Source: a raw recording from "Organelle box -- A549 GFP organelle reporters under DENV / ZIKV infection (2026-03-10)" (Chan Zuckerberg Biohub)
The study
Live A549 human lung adenocarcinoma cells, each well carrying one GFP-tagged organelle marker (NPM1, H2BC21, ACTB, SLC3A2 or G3BP1), were imaged in 3D every 6 h on a spinning-disk confocal, in two uninfected wells, one Dengue-infected well and one Zika-infected well per marker. The collection allows organelle reporters and label-free phase to be compared across these conditions.

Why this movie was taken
It is one field of an uninfected control well (A5) with the G3BP1 reporter, for comparison with other uninfected fields and with Dengue (C5) and Zika (D5) fields. Left panel: GFP-tagged G3BP1, a marker for stress granules, as a maximum projection that may not span the whole cell depth; gamma 0.7, fixed contrast, brightest parts can saturate. Right panel: label-free phase of the same field, one plane, reconstructed from brightfield. Scale 0.353 µm per pixel. There are only 4 frames, at 0, 6, 12 and 18 h after the first frame, so cells can move, divide or detach unseen between frames. No correction for bleaching, drift or focus was added. Fields of one well may overlap and are not independent replicates. The field was not chosen for what it shows and may be uneventful.

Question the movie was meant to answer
In uninfected cells, how is the G3BP1 signal distributed, and do it, cell shape or cell number change over 18 h?

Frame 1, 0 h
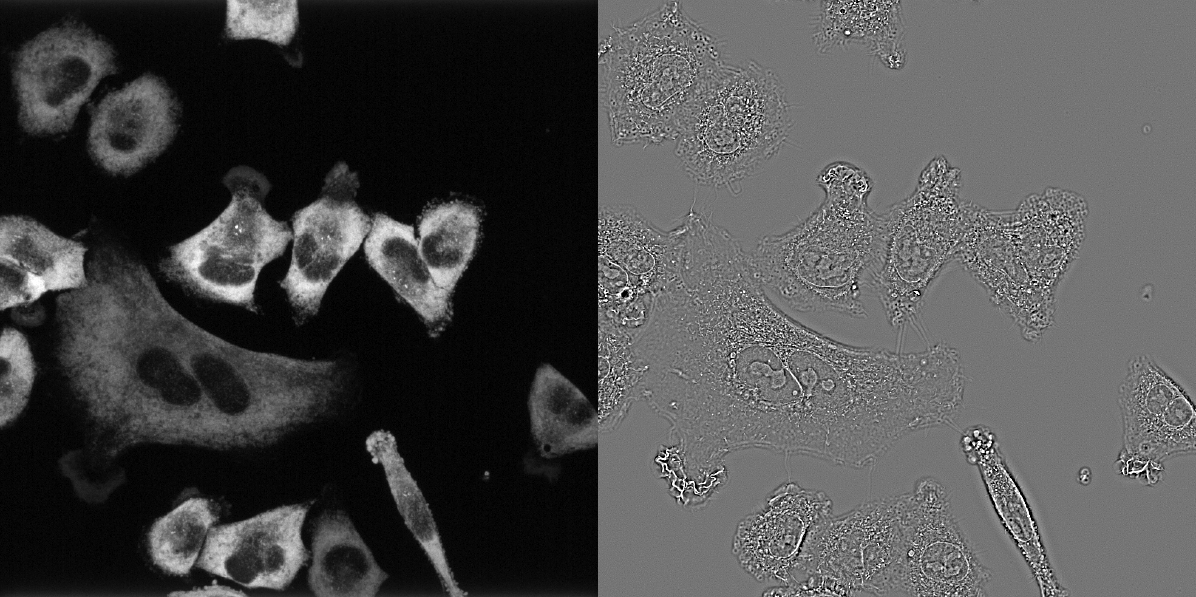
G3BP1 is in its resting state in these A549 cells: an RNA-binding protein spread through the cytoplasm and largely kept out of the nuclei, which stand out as dark ovals in nearly every cell. In other work, when stress blocks translation initiation, often through eIF2α phosphorylation, mRNAs released from ribosomes accumulate and G3BP1 crosslinks them into stress granules. Flaviviruses such as Dengue and Zika are known to interfere with this response, so this uninfected well sets the baseline.

No cell shows the many large cytoplasmic granules of a full stress response. A few cells in the central row carry several small bright puncta in a paler region beside the nucleus; these could be small G3BP1 condensates, but reporter aggregates or lysosomal material are equally possible.

The cells are sparse and vary in form. Several extend lamellae or ruffled edges, where G3BP1 is faint, probably because these protrusions are thin and poor in ribosomes and mRNA. One very large, flat cell contains two nuclei with prominent nucleoli in phase, suggesting an earlier failed cytokinesis or a fusion. Its weaker signal may reflect its thinness or lower reporter expression. A slender, spindle-shaped cell with a knobbly end is perhaps retracting or migrating.

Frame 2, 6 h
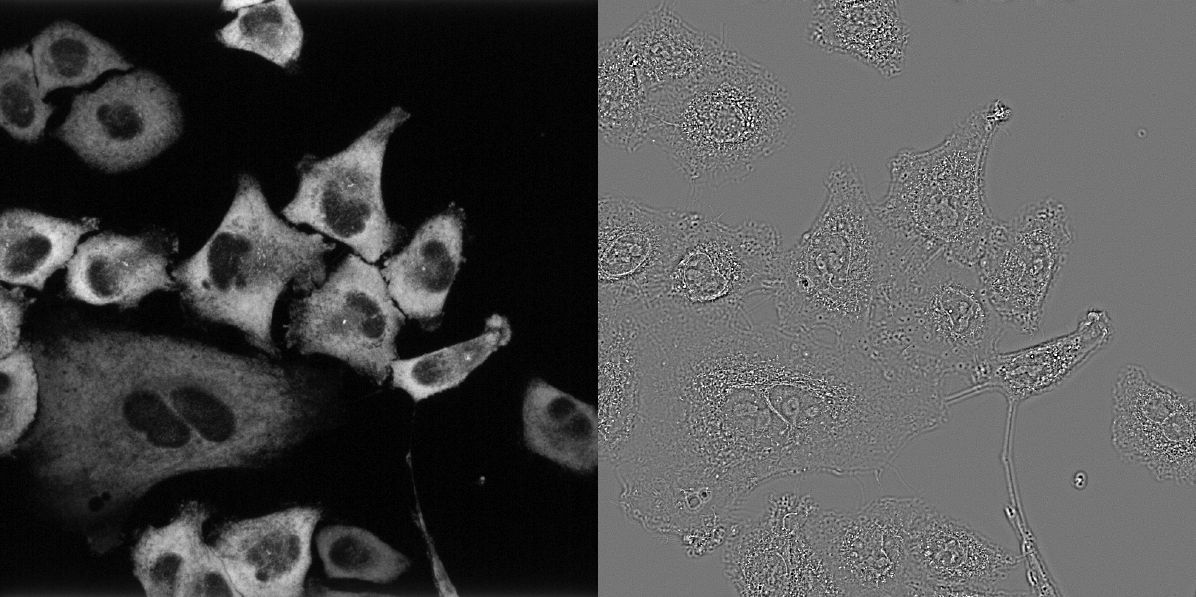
The cells have kept G3BP1 in its resting, dispersed state while they crawled and rearranged. It still fills the cytoplasm, spares the nuclei, and forms no field of stress granules. The central cells again carry only a few puncta, set in a paler zone beside an indented nucleus. That zone is probably the centrosome and Golgi region, where ribosomes are scarce, so perinuclear lysosomes or aggregates now seem likelier than stress granules.

The central row has loosened into a cluster with ruffled edges, as motile epithelial tumour cells do. The spindle-shaped cell most likely migrated into this group, about 50 µm in six hours: a compact body with a blunt protrusion now sits there, joined to its former position by a thread at least 70 µm long. The thread may be a rear held by slowly releasing adhesions, but it widens into a G3BP1-filled process at the field edge, so it could instead link to a second cell.

The large binucleate cell stays spread, with both nuclei together. Where it had a G3BP1-poor, heavily folded ruffle it now holds two round G3BP1-free vesicles, about 5 and 3 µm wide, probably macropinosomes; in other cells closing ruffles make these [PMC9630563].

An extra cell appears in the upper-left group, but division and entry from outside the field cannot be distinguished across six hours.

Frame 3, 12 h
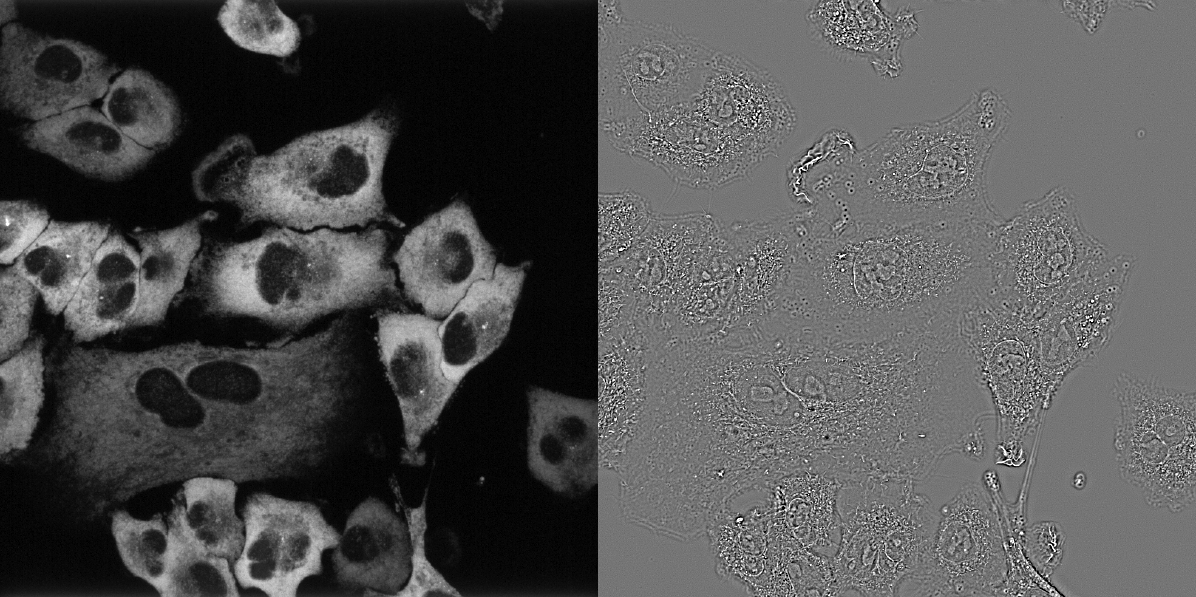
Over these six hours the cells migrate and pack together while G3BP1 stays dispersed in the cytoplasm, so nothing suggests a stress response despite the rearrangement. The few perinuclear puncta remain small and sit in the paler zone beside the nucleus, favouring a local compartment or aggregate over stress granules.

The central cells have changed direction, two now lying side by side. The upper one pushes out a broad, G3BP1-poor lamella whose strong phase texture suggests ruffling; round voids within it may be macropinosomes. The blunt protrusion on the tailed cell is gone, and the right-hand cells lie pressed together. One of them still trails a thread, which now clearly joins a branched spindle-shaped cell at the field edge, so the thread links two cells.

More cells now occupy the left-central row and lower group. In the row, a binucleate cell abuts a smaller cell: their facing nuclei taper to the same point on the shared border, where phase shows a compact dense body. This resembles sister cells still joined by a midbody, perhaps with trapped chromatin, so a recent division is the likeliest source of one newcomer; elsewhere cells could have moved in. No mitotic figure is visible. The large binucleate cell remains in interphase; its nuclei have turned but stay paired.

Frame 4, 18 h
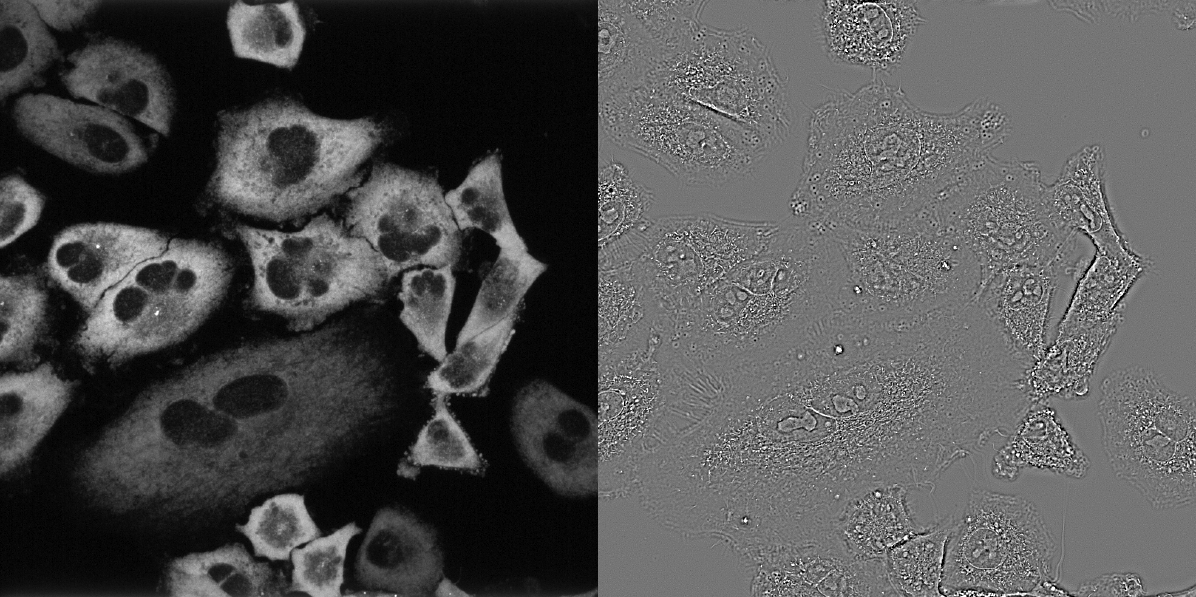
G3BP1 ends the 18 h in its resting state, dispersed through the cytoplasm and sparse in nuclei, while the cells keep regrouping. The puncta remain few and mostly in the pale juxtanuclear zone, so crowding and movement have not triggered visible stress-granule assembly.

In the left-central row, the binucleate cell and its small neighbour have given way to one cell with three nuclear lobes and no border between them. Its area, about 1,190 µm², is close to the two earlier cells together (about 1,070 µm²), so they probably merged as an unfinished cleavage furrow regressed, which chromatin trapped between sisters can cause [PMC8699595]. Departure of the small cell is less likely but was not excluded.

The right-hand group has opened into a chain of slender cells with a gap beside it, and a triangular cell hangs below by a narrow connection. The spindle-shaped cell once below could account for one newcomer; several of the others are small, so division is plausible. Two compact, touching cells in the lower group are perhaps new sisters.

The upper central cell has withdrawn its broad lamella. Its neighbour's already indented nucleus is now split into several lobes around the pale zone, perhaps from deformation around the centrosome and Golgi or from earlier missegregation. Small G3BP1-free voids there are probably vacuoles or lipid droplets. The large binucleate cell's G3BP1-rich body has narrowed modestly into an oval, but a thin margin remains spread in phase and both nuclei stay paired.

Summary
G3BP1 is an RNA-binding protein that disperses through the cytoplasm during active translation and, in other work, condenses with stalled mRNAs into stress granules when initiation is blocked. In this uninfected field it stayed dispersed and low in nuclei at 0, 6, 12 and 18 h. Only a few small puncta appeared, mostly in a paler zone beside the nucleus.

The cells themselves were active. At 0 h they were sparse, with ruffled protrusions and one slender spindle cell. By 6 h the central cells had regrouped, a compact cell trailing a long thread had joined them, and probable macropinosomes lay where the giant cell had ruffled. By 12 h cells had packed together at the left and below, one central cell extended a broad, G3BP1-poor lamella, and two left-row cells looked like sisters joined by a midbody. By 18 h that lamella was gone, the two joined cells had probably merged into one with three nuclear lobes, and the right-hand group had become a chain of slender cells. The large binucleate cell remained in interphase; its G3BP1-rich body narrowed modestly between 12 and 18 h while its thin margin stayed spread.

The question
Partly answered. All four frames clearly show diffuse cytoplasmic G3BP1, reduced in nuclei, without a field of stress granules; its level varies between cells, and some of that reflects thickness. Two other uninfected fields look alike, whereas in one Zika and one Dengue field several cells carry many bright granules spread through the cytoplasm by 12 h, so such granules would have been recognised here. Cell shape changes clearly, from loose, ruffled cells at 0 h to packed cells at 12 h and a slender chain at 18 h. Visible cells rise from roughly 16 or 17 to the low twenties, mostly by 12 h, but edge cells make this approximate. The midbody-like junction and small paired cells suggest some divisions, yet no mitosis was caught and immigration also contributes. Short-lived granules between frames would be missed, and one field cannot represent the well.

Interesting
1. Between 12 and 18 h a binucleate cell and a small neighbour seem to become one cell with three nuclear lobes. Furrow regression after trapped chromatin is a likely cause [PMC8699595]; fusion, or loss of the small cell, is possible. Lobed or indented nuclei are present from the first frame and in other uninfected fields, so they are a habit of these cells, from missegregation or deformation around the centrosome. A live DNA dye with membrane, lamin and centrosome markers, imaged every few minutes, would separate these; untagged cells would test for a reporter effect.

2. The giant cell keeps two paired nuclei for 18 h without dividing, while the pair turns by about 35°. It may be a polyploid cell in arrest after failed cytokinesis, or a fusion product. Binucleation is fairly certain, arrest is a guess. DNA content, p21 staining and longer tracking would test it.

3. Juxtanuclear puncta recur without spreading, here and in other uninfected fields. They could be lysosomal material, reporter aggregates or small condensates; I moderately favour the first two. Staining for LAMP1, poly(A) RNA and TIA1, plus cycloheximide, a known stress-granule inhibitor [PMC10824102], with arsenite as a positive control, would decide.

